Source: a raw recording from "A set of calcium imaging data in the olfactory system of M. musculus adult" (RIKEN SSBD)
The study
The authors use in vivo two-photon GCaMP imaging of sensory neuron cell bodies, their axon terminals in glomeruli, and mitral/tufted cells, comparing activity during nasal airflow and during odors at several dilutions.

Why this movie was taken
It is one trial of a collection made to compare airflow- and odor-related activity; narrow strips are scanned at about 28 Hz to follow single sniff cycles. A tracheotomized living mouse receives acetophenone 1:100 (read from the file label) for 12 s under artificial sniffing, one cycle per 0.6 s (inferred). Stimulus times were not recorded; onset near 55 s, hence offset near 67 s, is inferred from other trials in the series. The indicator is GCaMP3 in mitral/tufted cells, probably dendrites in glomeruli (inferred). Both panels show the same 509 x 24 µm strip, 0.66 µm per pixel. Top: gray fluorescence. Bottom: dF/F against the mean of 48-53 s; black no change, red +30%, yellow +80%, white +150% or more, blue -25%, cyan -50%. There are 264 frames, 0.106 s apart, each the mean of 3 scans, from 48.0 to 75.9 s of an 81 s recording. The maps are blurred; motion and bleaching are uncorrected.

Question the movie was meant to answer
Does fluorescence in this strip change around the odor period or with the sniff cycle, and if so where, when and in which direction?

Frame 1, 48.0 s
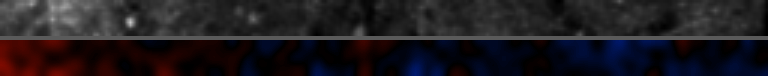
Mitral and tufted cells are the output neurons of the olfactory bulb. Each sends an apical dendrite into a glomerulus, where axons from sensory neurons expressing one receptor type release glutamate, while periglomerular and granule cells inhibit them. GCaMP3 in these cells brightens when synaptic input and spiking raise calcium, and dims when a tonically active cell is silenced. Airflow alone can drive the pathway, since many sensory neurons are known to respond to mechanical force, so with a sniff every 0.6 s these cells may already be rhythmically active before any odor. Acetophenone, inferred to arrive near 55 s, tests whether odor adds to, suppresses or re-times that activity.

The network is now in its airflow-only state. The tissue, probably dendritic tufts of several glomeruli, has uneven resting fluorescence: one end is brighter, with a few compact bright spots that may be dendrites or cell bodies. That end sits modestly above its 48-53 s mean, while patches toward the opposite end sit slightly below. Such opposed deviations could reflect glomeruli at different sniff phases or spontaneous activity, but noise, brain motion or bleaching could also produce them; one frame cannot decide.

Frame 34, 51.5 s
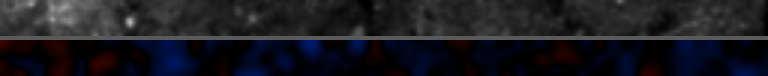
The mitral and tufted cells stay near their airflow-only resting level, with no lasting rise or fall before odor, yet part of the network already keeps time with the sniff. The bright end swings about 2-3% either side of its mean roughly every 0.6 s. A broad territory beyond the middle of the strip swings a little less and peaks at a different moment, and the tissue beside the bright end weakly does the opposite. In other work, airflow without odor entrains sensory and output neurons, at least partly through mechanosensation (PMC7378796). Weak airflow drive is therefore the likeliest cause, though sniff-linked tissue movement of about 0.1 µm could give a change this small.

Slower fluctuations ride on top. The bright end lost its early 6% excess by 48.8 s. The opposite end sank to about 9% below its mean at 48.6 s, rose about 4% at 50.3 s and was slightly below again by 51.0 s. Steady bleaching cannot explain reversals in both directions; spontaneous input shared by sister dendrites could, and so could slight movement in depth.

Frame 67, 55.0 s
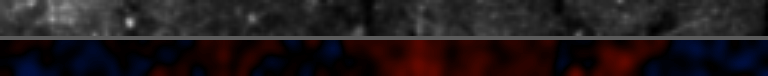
Two neighbouring dendritic territories in the half away from the bright end become briefly more active, each on its own time course. The narrower, about 65 µm wide and flanked by dark gaps, rises to about 10% above baseline at 53.2 s, is still near 7% at 53.8 s, falls to about 2% by 54.4 s and is near 5% at 55.0 s. It has no clear sniff rhythm, so slow spontaneous activity fits it best, and it precedes the inferred odor onset. The far end rose too, about 8% at 53.0 s, then sank to about 7% below baseline by 54.5 s.

The adjoining territory, roughly 130 µm wide, instead pulses by about 2% either side with the sniff. Its pulse at 54.9-55.0 s is the largest so far, about 6% across most of its width. The changes largely stop at the gaps, so the territories are probably separate glomeruli, each with sister tufts sharing sensory input and dendritic coupling. The last pulse coincides with the inferred odor onset, but one slightly larger pulse cannot establish an odor response, and small depth shifts remain possible.

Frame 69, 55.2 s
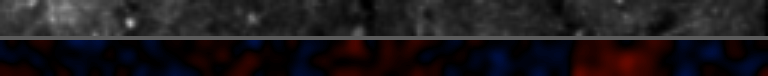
The wider territory finishes its brief pulse, losing its roughly 6% rise within about 0.2 s and returning to baseline by 55.2 s, with its dendrites patchy on the way down. A rise and fall lasting about 0.4 s fits one cycle of the weak sniff rhythm this territory already showed in airflow alone. It therefore looks like a slightly large airflow pulse, perhaps with a first trace of odor, rather than the start of a sustained response.

Across the gap, the narrower territory does not take part: it stays about 5-6% above baseline. One territory pulsing while its neighbour holds again suggests separate glomeruli. In other work, neighbouring glomeruli can differ in sniff phase, but here the narrower one shows no pulse to compare. The bright end shows no coherent change. These changes are small enough for noise or a slight depth shift to contribute, so they are weak evidence about the odor.

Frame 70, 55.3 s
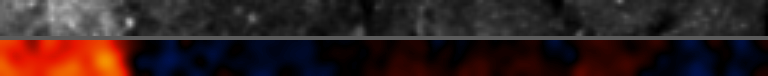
The mitral/tufted dendrites at the bright end switch on together, the first strong activation in this trial. From about baseline at 55.2 s, they reach roughly 30-50% above it within one 0.1 s frame, and their resting fluorescence visibly brightens too. The active zone is about 85-90 µm wide, ends abruptly at one side and runs out of the strip at the other, so it is probably part of one glomerulus whose sister tufts share receptor input.

The timing suits the first odor-laden sniff, with acetophenone driving synchronous glutamate release from sensory axons and calcium entering the dendrites through glutamate receptors and voltage-gated channels. Movement or bleaching would hardly produce so large a rise with such a sharp edge while other structures hold position; sniffing alone had moved this territory by only 2-3%.

The tissue just beyond the edge is only about 3% below baseline, too weak to claim lateral inhibition. The narrower and wider distant territories stay within their pre-odor range, so neither yet responds.

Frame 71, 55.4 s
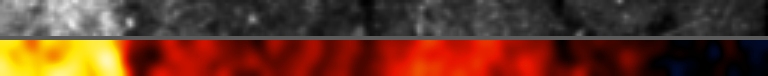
Odor drive now recruits more of the bulb. The bright-end dendrites keep filling with calcium, going from roughly 30-50% to about 65-110% above baseline in 0.1 s, with the same sharp edge. The wider distant territory joins about one frame later, climbing from near baseline to about 20-40% across most of its width, well beyond its earlier flicker. Its glomerulus may receive weaker or later receptor input, since acetophenone at this dilution probably engages several receptor types with different affinities, though a slow indicator can also make weak responses look late.

The tissue between them turns on in the same frame, from slightly below baseline to about 15-20% above, which removes the hint of lateral inhibition. A less active notch beside the bright end argues against simple light spread from there; weakly driven dendrites or out-of-focus neuropil are likelier. The narrower territory is only faintly raised and the far end stays near baseline, so a uniform brightness change cannot explain this. Whether the responses last or repeat with each sniff is still open.

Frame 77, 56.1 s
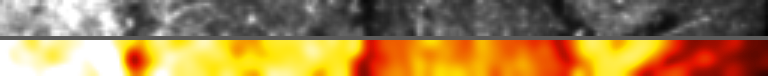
Acetophenone now drives dendrites along the whole strip, but each territory follows its own time course. The bright end reaches roughly 120-150%, the top of the measurable range, and holds. The tissue beside it climbs from about 20% to near 100% by 55.7 s, with curved processes brightening and a sharp stop at the dark gap. I earlier suggested weak drive or out-of-focus neuropil there; it is probably a strongly driven glomerulus. A small bright body near its border barely responds, so it is perhaps a cell outside the active circuit.

The narrower territory starts about 0.1 s later and reaches about 80% by 55.9 s. The far end follows after about 0.4 s and reaches 20-30%, including a thin, probably dendritic process. Different receptor affinities and local inhibition could stagger these onsets.

The wider territory reaches 45-50% at 55.5-55.6 s, falls to about 30% by 55.9 s, then climbs to nearly 60% by 56.1 s, and the bright end dips slightly with it. That spacing matches one sniff, so odor appears to enlarge the weak airflow rhythm several-fold, though one repeat cannot prove it. Steadier plateaus elsewhere may reflect sustained firing or slow GCaMP3 decay.

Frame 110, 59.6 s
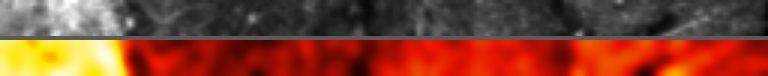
The glomerular territories now part ways under continuing odor, and odor drive arrives in pulses. The wider territory fills and empties every 0.6 s, between about 50-65% and 25-40%, and the bright end pulses with it, its peaks sagging only from about 140% to 120% while its troughs reach about 95%. Receptor drive to both probably persists from sniff to sniff.

The bright end's roughly 150 µm neighbour slides from near 100% to about 45-50% by 57.9 s and 20% by 59.6 s, and its curved processes dim. Because the bright end holds beside it, bleaching or falling odor supply alone is unlikely. Receptor adaptation, which in other work explained reduced glomerular responses after 30 s of odor (PMC4585128), synaptic depression or growing periglomerular inhibition could each silence it.

The narrower territory holds near 75-80% until 57.3 s, drops to about 26% at 58.7 s, rebounds above 40% at 59.0 s and sits near 37%. The far end peaks near 60% at 57.7 s, its process near 75%, when the wider territory is at a trough, and pulses on in that opposite phase. It rises once as the narrower territory falls, but both are low at 58.7 s and both up at 59.0 s, so simple reciprocal inhibition between them fits poorly.

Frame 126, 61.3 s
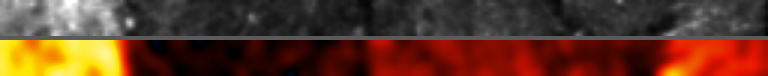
Sniff-locked firing under odor continues in the wider territory and the bright end together. The wider territory's dendrites rise to about 40-50% at 59.8, 60.4 and 60.9 s and fall to about 17-25% at 60.1, 60.7 and 61.3 s, close to the inferred 0.6 s cycle. The whole bright end swings in step, between about 85-95% and 115-120%, so these separate glomeruli probably share a sniff phase. Movement is an unlikely cause: the bright landmark body beside the border keeps nearly constant brightness through the cycle. The bright end otherwise remains strongly driven.

The neighbouring territory loses its last 15-20% and reaches baseline by about 61 s, without convincing suppression below it. Its odor response has adapted or been inhibited despite continued drive next door.

The narrower territory decays from about 40% to roughly 10%, dropping most clearly between 59.8 and 60.2 s. The far end climbs only afterwards, from about 16% at 60.2 s to 40% at 60.8 s, its process locally reaching about 70%. That delay gives reciprocal inhibition little support. The process instead brightens at each trough of the wider territory, near 60.1, 60.6 and 61.2 s, as expected if its glomerulus receives drive at a later sniff phase or is inhibited when the others fire.

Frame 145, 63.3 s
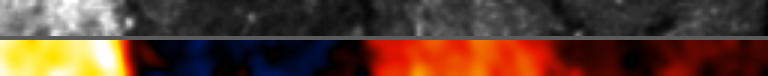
The wider territory keeps pulsing with every inferred sniff, while the far end pulses weakly in the opposite phase as its response shrinks. Dendrites in the wider territory rise to about 40% at 61.6, 62.1, 62.75 and 63.3 s and fall to about 16-18% at 61.9, 62.5 and 63.1 s. The strongly driven bright end swings fully in step, between about 80% and 110%. The far-end process is instead strongest near 61.2, 61.8, 62.3 and 63.0 s. Its glomerulus may receive receptor drive at a different sniff phase, or be inhibited by the others; the same sniffs left it almost flat before odor, so motion alone is unlikely to produce the swing.

Overall, the far end fades from about 30% to below 10%, perhaps through adaptation. The narrower territory does not follow it: it rises from about 10% to 20% by 62.3 s, then falls to near 5% at 63.3 s, with no clear sniff rhythm.

The bright end's neighbour drifts to about 2-3% below baseline on average, with patches near 8%. Its tonic firing may be slightly suppressed, but bleaching could explain such a small loss.

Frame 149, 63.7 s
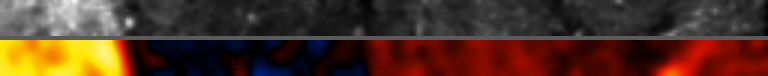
The mitral/tufted territories pass through one phase of the sniff cycle in opposite directions. The wider territory holds near 40% until 63.4 s, then loses calcium across its whole width, reaching about 15% by 63.7 s, about as deep as its previous troughs. The bright end sags with it, from about 110% to under 80%, so the two glomeruli probably still share a drive phase. Between sniff inputs, firing likely pauses and calcium is cleared, perhaps helped by periglomerular inhibition. A fall over about 0.3 s is compatible with GCaMP-type indicators, whose fluorescence decays at roughly 1-5 per second (PMC4630588).

During the same fall, the far-end process climbs from about 15% to near 30%, locally about 50% at its base, and the tissue around it doubles to nearly 20%. Later receptor drive or release from inhibition could explain the opposite phase. The process also looks sharper, as it would either by brightening against a dim background or by moving into focus. Movement is the less likely of the two, because landmark bodies barely shift or change brightness and the same sniffs hardly altered the far end before odor. The bright end's neighbour stays near or slightly below baseline.

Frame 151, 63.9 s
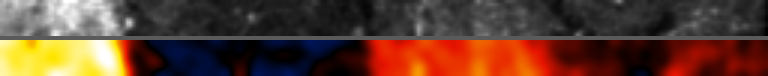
The next sniff re-drives the mitral/tufted dendrites of the wider territory and the bright end together. The wider territory climbs from about 15% to 26% and then 38% above baseline within 0.2 s, about 0.6 s after its last peak near 63.3 s, and an upright process inside it brightens to about 50%. The bright end recovers to about 110%, higher near its border. Fresh glutamate release from sensory axons probably triggers a new round of firing and calcium entry, so the trough was a pause between sniffs rather than the end of the odor response.

The far-end process is still raised at 63.8 s and drops from about 27% to 20% at 63.9 s, one frame after the wider territory has begun to rise. A single-frame offset is within the sampling error of a simple half-cycle opposition, so it does not by itself separate later receptor drive from delayed inhibition. The narrower territory stays near 6% and the bright end's neighbour slightly below baseline, so this sniff does not visibly re-excite either one.

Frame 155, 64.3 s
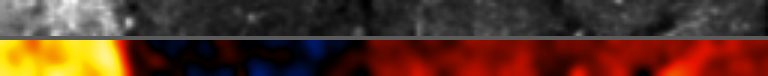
The sniff-locked alternation completes another cycle, with the wider territory and bright end emptying of calcium while the far end fills. The wider territory's dendrites hold near 37% at 64.0 s, then fall across the whole glomerulus to about 16% by 64.3 s, 0.6 s after their last trough. The bright end dips in step, from about 105% to 80%. That is a similar absolute loss but a smaller fraction, as expected if stronger drive leaves more calcium between sniffs.

The far-end process climbs from about 20% to 30%, locally near 45% at its base, again in the opposite phase. Later receptor input or release from inhibition could explain this.

The narrower territory rises from about 6% to 17%, starting at 64.0 s while the wider territory is still near its peak. It has shown no regular 0.6 s rhythm in earlier cycles, so this slow rise is better read as one of its own irregular fluctuations than as a late response to this sniff. The bright end's neighbour stays at or just below baseline, still disengaged.

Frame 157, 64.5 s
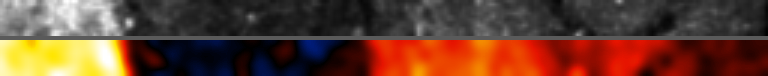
The next sniff refills the wider territory's dendrites with calcium, continuing the 0.6 s rhythm. They jump from about 16% to 31% above baseline by 64.4 s and 40% by 64.5 s, strongest, above 50%, along upright, probably dendritic processes. The bright end recovers to about 110%, higher toward its border. Synchronous receptor input probably drives both glomeruli, while the bright end's neighbour stays at or slightly below baseline.

The far end empties in exchange, falling from about 20% to 9% while its process drops from 30% to 16%. The fall starts in the same frame as the wider territory's rise, a simple half-cycle opposition. The process blurs as it dims, so a little depth motion is possible, but the loss is no faster than the wider territory's own falls between sniffs, and a decay over a few tenths of a second suits GCaMP3.

The narrower territory instead keeps climbing, to about 25%, through both the last trough and this peak. Its slow rise is independent of the sniff pulses in the other territories, so it probably follows its own input or local inhibition.

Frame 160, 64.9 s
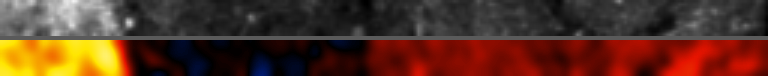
The mitral/tufted dendrites of the wider territory enter another pause between sniffs, while the far end activates in their place. The wider territory loses calcium in steps, from about 40% above baseline to 34%, 25% and then 16% at 64.9 s, about 0.5-0.6 s after its last trough. It filled in about 0.2 s but takes about 0.3 s to empty, as expected for a burst of receptor-driven calcium entry followed by slower clearance and GCaMP3 decay. The bright end sags too, from about 110% to 75%, with weaker patches.

The far end climbs gradually from about 9% to 22%, its process from 16% to 26%, probably through later receptor drive or release from inhibition. The process also sharpens again, so some depth motion may contribute.

The narrower territory now drifts down from about 25% to 16%, having risen through the previous trough, so its slow changes line up with neither phase. The bright end's neighbour remains near baseline, with no convincing suppression.

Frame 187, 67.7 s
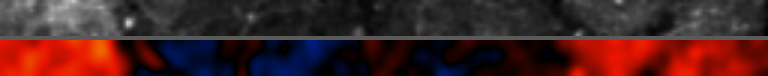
The mitral/tufted dendrites driven by acetophenone now lose that drive, close to the inferred odor offset near 67 s. Until then the pulses continue unchanged: the wider territory peaks at about 35% and the bright end at 100-107% every 0.6 s, the last time at 67.0 s. The next pulse, due near 67.6 s, fails in both. The wider territory drains from 37% to baseline by 67.7 s, below its usual 15% trough, and the bright end from 100% to about 32%. The smooth fall over a few tenths of a second fits GCaMP3 decay once input stops. A missed pulse in two glomeruli at once suggests the shared sensory drive was interrupted, by odor-free air or a break in flow at the valve, though brief shared inhibition is possible.

The narrower territory rises from about 14% at 66.8 s to 26% by 67.3 s and holds there. The rise begins before the others fail, so it may be another of its own fluctuations as well as an off-response; bleaching cannot explain it. The far end peaks near 30% at 67.4 s and slips back to 20%.

The bright end's neighbour goes from near baseline to about 4% below it, with patches near 10%, which suits weak suppression or slow bleaching.

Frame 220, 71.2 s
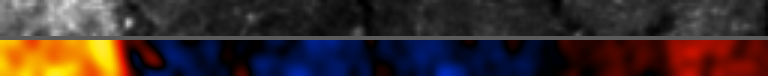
The mitral/tufted dendrites at the bright end resume sniff-locked pulsing after the inferred odor offset, while the wider territory stays silent. They bottom out at about 22% above baseline at 67.9 s, having missed one pulse, then jump to about 60% at 68.3 s and 80% by 69.4 s. They keep pulsing every 0.6 s, with peaks near 65-80% and troughs near 45-50%, through 71.2 s. The last fall was therefore a brief interruption, not lasting loss of drive. In other work, small responses just after odor were attributed to odorant incompletely cleared from the nose (PMC6597857), and that would suit a sensitive receptor here; a true off-response is also possible. The swing is several times the 2-3% airflow rhythm this territory showed before odor. Without recorded valve times these cannot be separated.

The wider territory and the bright end's neighbour settle about 6% below baseline, with patches to 14%. In the neighbour the step down comes as the others shut off, so loss of tonic firing or of faint out-of-focus glow fits better than bleaching alone.

The narrower territory falls to about 5% by 68.9 s, rebounds to 22% at 69.6 s and fades; the far end declines unevenly from about 20% to 15%, with no clear sniff rhythm in either.

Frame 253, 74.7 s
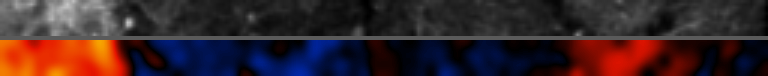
The bright end's mitral/tufted dendrites slowly lose their post-odor activity but still pulse with every sniff. Their peaks fall from about 67% at 71.8-72.4 s to 55% at 73.0-73.6 s and 42% at 74.7 s, and their troughs from about 40-45% to 25%. GCaMP3 would lose an unsupported signal within about a second, so each sniff probably still triggers firing that weakens as acetophenone clears from the nose. Self-sustaining dendritic excitation could add to the tail, but would not by itself keep the sniff rhythm.

The wider territory hovers about 4-7% below baseline, with a brief return to about 2% below near 73.5 s. Such wobbling shows that not all of its deficit can be bleaching, but is too small to prove recovery. The bright end's neighbour stays about 6-9% below baseline, leaving suppression and bleaching unresolved.

The narrower territory falls to about zero by 73.3 s, then rises across its width to about 20% at 74.7 s, while the far end declines from about 12% to near zero. The narrower territory also rose before odor and follows no sniff rhythm, so this may be returning spontaneous activity; depth motion could also contribute.

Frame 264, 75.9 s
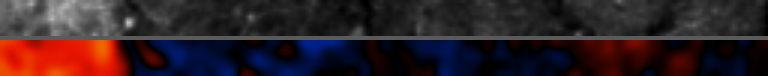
The bright end's mitral/tufted dendrites still pulse about once per sniff some 8 s after the inferred odor offset. Their calcium falls from about 40% above baseline to 21% at 75.2 s, refills to 36% at 75.4 s, dips to 20% at 75.7 s and returns to 33% by 75.9 s. This roughly 0.6 s rhythm supports continuing sensory drive, probably from lingering acetophenone, over passive GCaMP3 decay. Airflow alone fits less well, because the pulses are several times larger than the 2-3% rhythm this territory showed before odor.

The narrower territory declines overall from about 20% to 7%, with a slight pause near 75.4-75.5 s that is too small to count as a sniff pulse. Landmark bodies hold position and brightness, so movement is unlikely to account for the bright end's swing.

The wider territory stays about 3-7% below baseline and the bright end's neighbour about 6-8% below. The trial therefore ends with sustained, sniff-modulated excitation in one territory and weak reduction in two, which may be suppression, bleaching or both.

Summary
Mitral/tufted dendrites receive glutamate from receptor-specific sensory axons within glomeruli, while local interneurons restrain them; GCaMP3 reports the resulting calcium. Before odor (48-55 s), these dendrites showed slow local fluctuations and a weak sniff rhythm of about 2% either side, clearest at the bright end and in the wider territory. Near the inferred odor onset, the bright-end territory rose within one frame at 55.3 s and reached roughly 120-150% above baseline by 56.1 s, the top of the display range. Its neighbour and the wider territory followed at 55.4 s, reaching about 100% and 60%, then the narrower territory at 55.5 s and the far end at 55.8 s.

Under continuing odor the territories, probably separate glomeruli, diverged. The bright end stayed strongly active, its neighbour returned to baseline by about 61 s, and the wider territory and bright end pulsed together every 0.6 s, the wider one between about 16% and 40% after 61 s. The far end pulsed weakly in the opposite phase. After 67.0 s both main territories missed one pulse. The wider territory then stayed silent, while the bright end resumed pulsing, peaked near 80% at 69.4 s and still reached 33% at 75.9 s. Adaptation, inhibition and lingering odor are plausible causes, but none was tested.

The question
The movie answers largely yes. Fluorescence rises around the inferred odor period, beginning at 55.3-55.4 s, strongest at the bright end and reaching every territory within about 0.6 s. Three repeat trials of this field show nearly the same order, the same divergence and the same missed pulse at the end of odor. Weak decreases, about 4-9% in the bright end's neighbour and the wider territory, follow late or after odor. They recur in the repeats for the neighbour, where part comes as a step at odor offset, so bleaching alone is unlikely to explain them.

Sniff-cycle modulation is clear. Under odor the wider territory and bright end swing by about 12 and 15 percentage points either side of their means at 0.6 s, in phase; the far end swings by about 4 in the opposite phase, and the narrower territory shows no consistent rhythm. Weak coupling to airflow alone is present before odor, and the timing between territories repeats across four trials. It is small enough that movement cannot be excluded. Without recorded sniff and valve times, the phase relative to inhalation stays unknown.

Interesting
First, the bright end's neighbour lost a near-100% response within about 5 s while the bright end held. This could mean glomerulus-specific adaptation or growing inhibition; in other work, reduced glomerular responses after long odor exposure reflected reduced sensory input (PMC4585128). I am confident of the divergence, but not of its mechanism. Imaging receptor axon terminals and mitral/tufted dendrites together, with and without GABA receptor blockers, would separate input loss from inhibition.

Second, the far end fills when the wider territory and bright end empty. Different input phases or lateral inhibition could explain this. I am fairly confident of the opposition, because it recurs in the repeats and the same sniffs hardly changed the far end before odor, but less sure of its cause, because the far-end process also sharpened and blurred. A calcium-insensitive second fluorophore, recorded sniff timing and altered sniff rates would test it.

Third, the bright end skipped a single pulse at the inferred offset and then pulsed for at least 8 s more, several times more strongly than to airflow before odor. A break in flow at the valve followed by lingering odor, or brief inhibition followed by a network after-response, is possible. I am sure it persisted, but unsure why. Valve and odor-concentration recordings, stopping airflow after odor, and terminal imaging would discriminate.

